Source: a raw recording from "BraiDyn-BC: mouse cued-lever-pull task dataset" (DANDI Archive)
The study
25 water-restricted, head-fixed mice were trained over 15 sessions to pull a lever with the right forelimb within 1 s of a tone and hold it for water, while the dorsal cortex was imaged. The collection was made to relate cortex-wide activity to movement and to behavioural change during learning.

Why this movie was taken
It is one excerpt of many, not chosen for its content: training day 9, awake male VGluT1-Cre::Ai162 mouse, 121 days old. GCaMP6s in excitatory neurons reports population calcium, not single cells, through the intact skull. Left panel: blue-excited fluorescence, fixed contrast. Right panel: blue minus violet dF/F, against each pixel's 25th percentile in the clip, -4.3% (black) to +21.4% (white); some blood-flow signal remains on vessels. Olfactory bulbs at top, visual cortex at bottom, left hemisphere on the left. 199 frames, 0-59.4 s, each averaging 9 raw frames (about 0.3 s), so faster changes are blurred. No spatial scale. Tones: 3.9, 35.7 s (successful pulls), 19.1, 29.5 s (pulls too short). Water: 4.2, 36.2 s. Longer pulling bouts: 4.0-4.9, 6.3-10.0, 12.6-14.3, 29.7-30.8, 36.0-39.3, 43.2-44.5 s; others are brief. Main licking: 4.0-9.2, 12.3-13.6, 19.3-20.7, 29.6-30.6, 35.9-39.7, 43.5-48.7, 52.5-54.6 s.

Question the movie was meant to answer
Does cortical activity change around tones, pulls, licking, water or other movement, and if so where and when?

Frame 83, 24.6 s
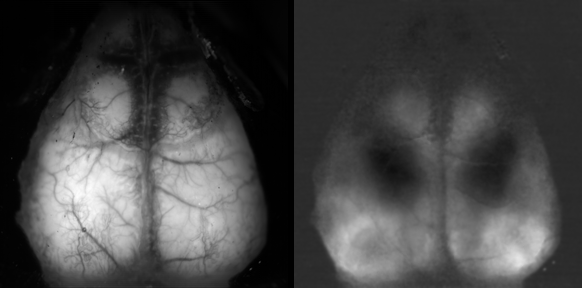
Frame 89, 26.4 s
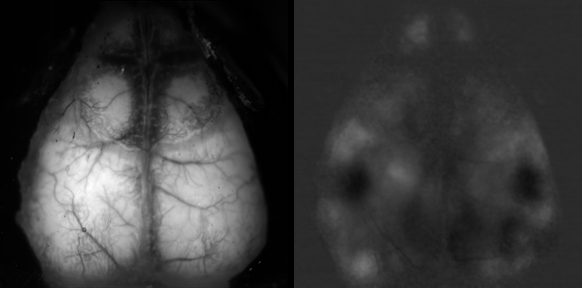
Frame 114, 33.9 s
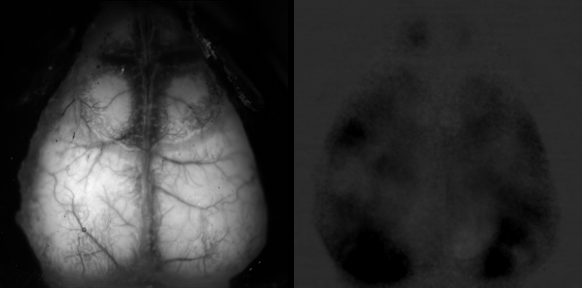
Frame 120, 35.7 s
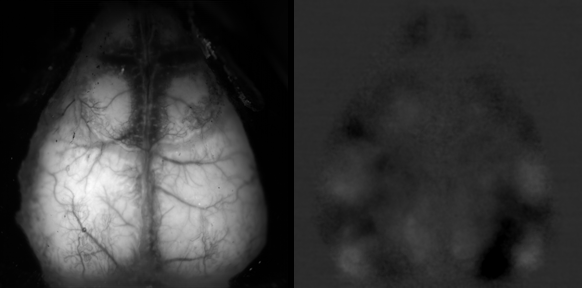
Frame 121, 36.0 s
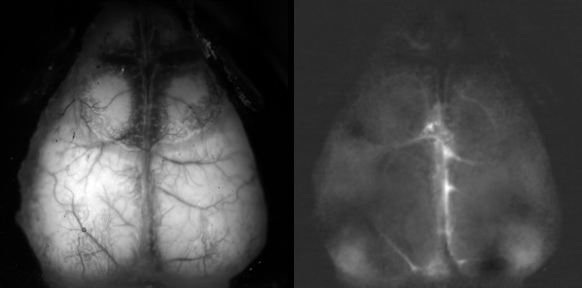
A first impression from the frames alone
Brief visual-medial network event with limb cortex switched off, just before self-initiated action. Frames at 24.6 and 52.2 s show nearly the same pattern: visual, medial posterior and medial frontal cortex rise on both sides while two well-bounded medial somatosensory troughs remain. A pull at 25.0 s and licking at 52.5 s, then a pull at 52.8 s, follow within about half a second. The limb and trunk troughs then fill and, in the second event, become active by 53.7 s. The visual lead is right at 24.3-24.6 s and left at 52.2 s, when the left exceeds the display range after rising in one frame. Established: visual, retrosplenial and medial frontal areas are connected. Inference: this could be a transition state from disengagement to action, a gaze or blink event, or an arousal burst. The slight head shift in the same direction each time suggests a posture change accompanies it.

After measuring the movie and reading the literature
Tiny head shifts coincide with visual-midline cortex bursts
In three further recordings from two mice, 11 of 19 tiny one-way shifts of the brain image came with a burst in visual and midline cortex, against 0 of 42 shifts the other way; 7 of those 11 were away from any lever pull or lick, so the burst is not simply preparation for action, and its cause is untested.

Twice in this minute the same picture appears across the cortex. At 24.6 and 52.2 s visual cortex brightens on both sides with retrosplenial and medial frontal cortex, while medial somatosensory cortex stays dark. The onset maps agree (r = 0.83). The blue-only panel shows it too.

What could not be tested comes first. I had no eye, face or pupil record, no violet movie and no frames faster than 0.3 s. Cause and order are open.

'Limb cortex switched off' is wrong. It was at rest before each event and its surroundings rose; it became active about a second later in both.

The first reader's head shift is the useful lead. The image moves rigidly by 0.1 to 0.2 pixel at both events. Neither brightening nor shift can fake the other. I used the shift as a marker in other movies. In two later sessions of this mouse and one of a second mouse, 15 of 19 such shifts matched the map and 11 of 19 met a stricter rule requiring visual and retrosplenial rises; opposite shifts gave 1 and 0 of 42. Conversely 13 of 17 full events in all five movies had the shift. The counts also speak against a fixed link: 8 of 19 shifts lacked the full pattern, 4 of 17 events lacked the shift, one mouse did not show it (0 of 1) and another was ambiguous (1 of 3).

As preparation for action the evidence is weak. Both main events precede a lick or pull, and 10 of 19 shifts lie near one, but 7 of the 11 full-pattern shifts do not, and following action never beats chance. With few events this is not excluded. Load-sensor values are low around the events in one movie only.

A gaze shift, blink or small head movement is my leading inference, about 45%. Related findings exist: visual, retrosplenial and M2/cingulate areas respond together to gratings (PMC4458613), mouse V1 responds to saccades with the retina silenced, and head-fixed mice attempt head turns with saccades. Arousal and stray light remain real rivals; the source paper ties visual and retrosplenial traces to pupil dilation.

Averaging nine frames could hide a sequence but not create the map; the percentile baseline affects how dark the trough looks, so I relied on changes.

The source text and captions read do not describe these events. What remains new is modest: the coincidence of a known set of areas with one direction of tiny image shift, in two mice. The archive's videos could settle what the movement is.

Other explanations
1. State that precedes self-initiated action (first reader): about 15%. For: 2 of 2 main-movie events precede a lick or pull by 0.3 to 0.4 s; 10 of 19 shift onsets in the three movies lie near action, 7 of 9 in rec_16131011, though action is frequent there. Against: pull or lick from -0.3 to 0.9 s follows 2/2, 0/3, 2/4, 2/7, 0/1, 1/2 events (main, 1008, 1011, 0884, 0728, 1099), none beyond chance (lowest p 0.086); only 2 of 9 spontaneous onsets in the main movie, and 3 of 44 in the others, have the event. Small numbers; not excluded.
2. General arousal or pupil burst: about 20%. For: the source paper says RSC and VISp traces match pupil dilation. Against: one-frame onset and dependence on shift direction. Pupil untested.
3. Visual input from stray light, lid opening or a paw in view: about 15%. For: V1, RSC and M2/cingulate respond together to gratings; left-right asymmetry; ring-shaped visual response, rec_16131008 frame 63. Against: task in darkness, light shield; stray light not measured.
4. Motion, blood-flow, illumination or processing artefact: about 5%. The midline sinus brightening near 53 s is probably vascular and was not used.

PROCESSING: each frame averages 9 raw frames, so 0.3 s binning hides order and could make a sequence look simultaneous; it cannot create the map. The 25th-percentile baseline sets absolute darkness of the trough, so only changes are used. Clipping hides the left visual peak. The violet subtraction cannot have made it, since the blue panel shows it. Authors' motion correction may leave or shape residual shifts. A 60 s excerpt per session gives few events.

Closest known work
Nearest: PMC4458613 (opened, passages): wide-field GCaMP3; V1, retrosplenial and M2/anterior cingulate respond to gratings, the latter smaller and later. Same: the set of areas. Differs: light anaesthesia, visual stimulus, no head shift.
PMC9534749 (opened, passages): V1 responds to saccades even with retinas silenced, via pulvinar; about 3 per minute. Differs: V1 recordings, not cortex-wide.
PMC8747496 (opened, passages): head-fixed mice make attempted head rotations with saccades. Differs: no cortical imaging; rotation, not a front-back image shift.
PMC9671502 (opened, passages): cortex-wide activity before self-initiated pulls; limb cortex most informative, visual latest. Differs: slow pre-action signals.
PMC12307678 (opened): source; pupil-linked VISp/RSPagl.
PMC10506534 (opening of abstract only): saccade-responsive neurons across visual areas.
Left as new: only the coincidence of this map with one direction of sub-pixel image shift in awake, untriggered behaviour, in two mice.

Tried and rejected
Registration call failed on an argument; replaced by a gradient fit checked with a known shift. Template correlation alone was too permissive: it matched times when frontal cortex was falling, so visual and RSC rises were required. Shift relative to the median mislabelled rec_16130728; the modal resting position was used. A check counted 20 onsets with looser separation; the stricter 19 are reported. The projection is also high for rec_16130728 (1 onset) and rec_16131099 (3 onsets), but frontal or S1m falls there, visual rise alone is not significant (p 0.45, 0.21) and 1 of 4 meets the full rule; not counted as repeats. Shift threshold and full rule were chosen after seeing these data. Circular shifts treat frames within a movie, not mice, as the sample. Maps aligned by whole-image offsets. One search refused, so a reanalysis of this dataset could be missed.

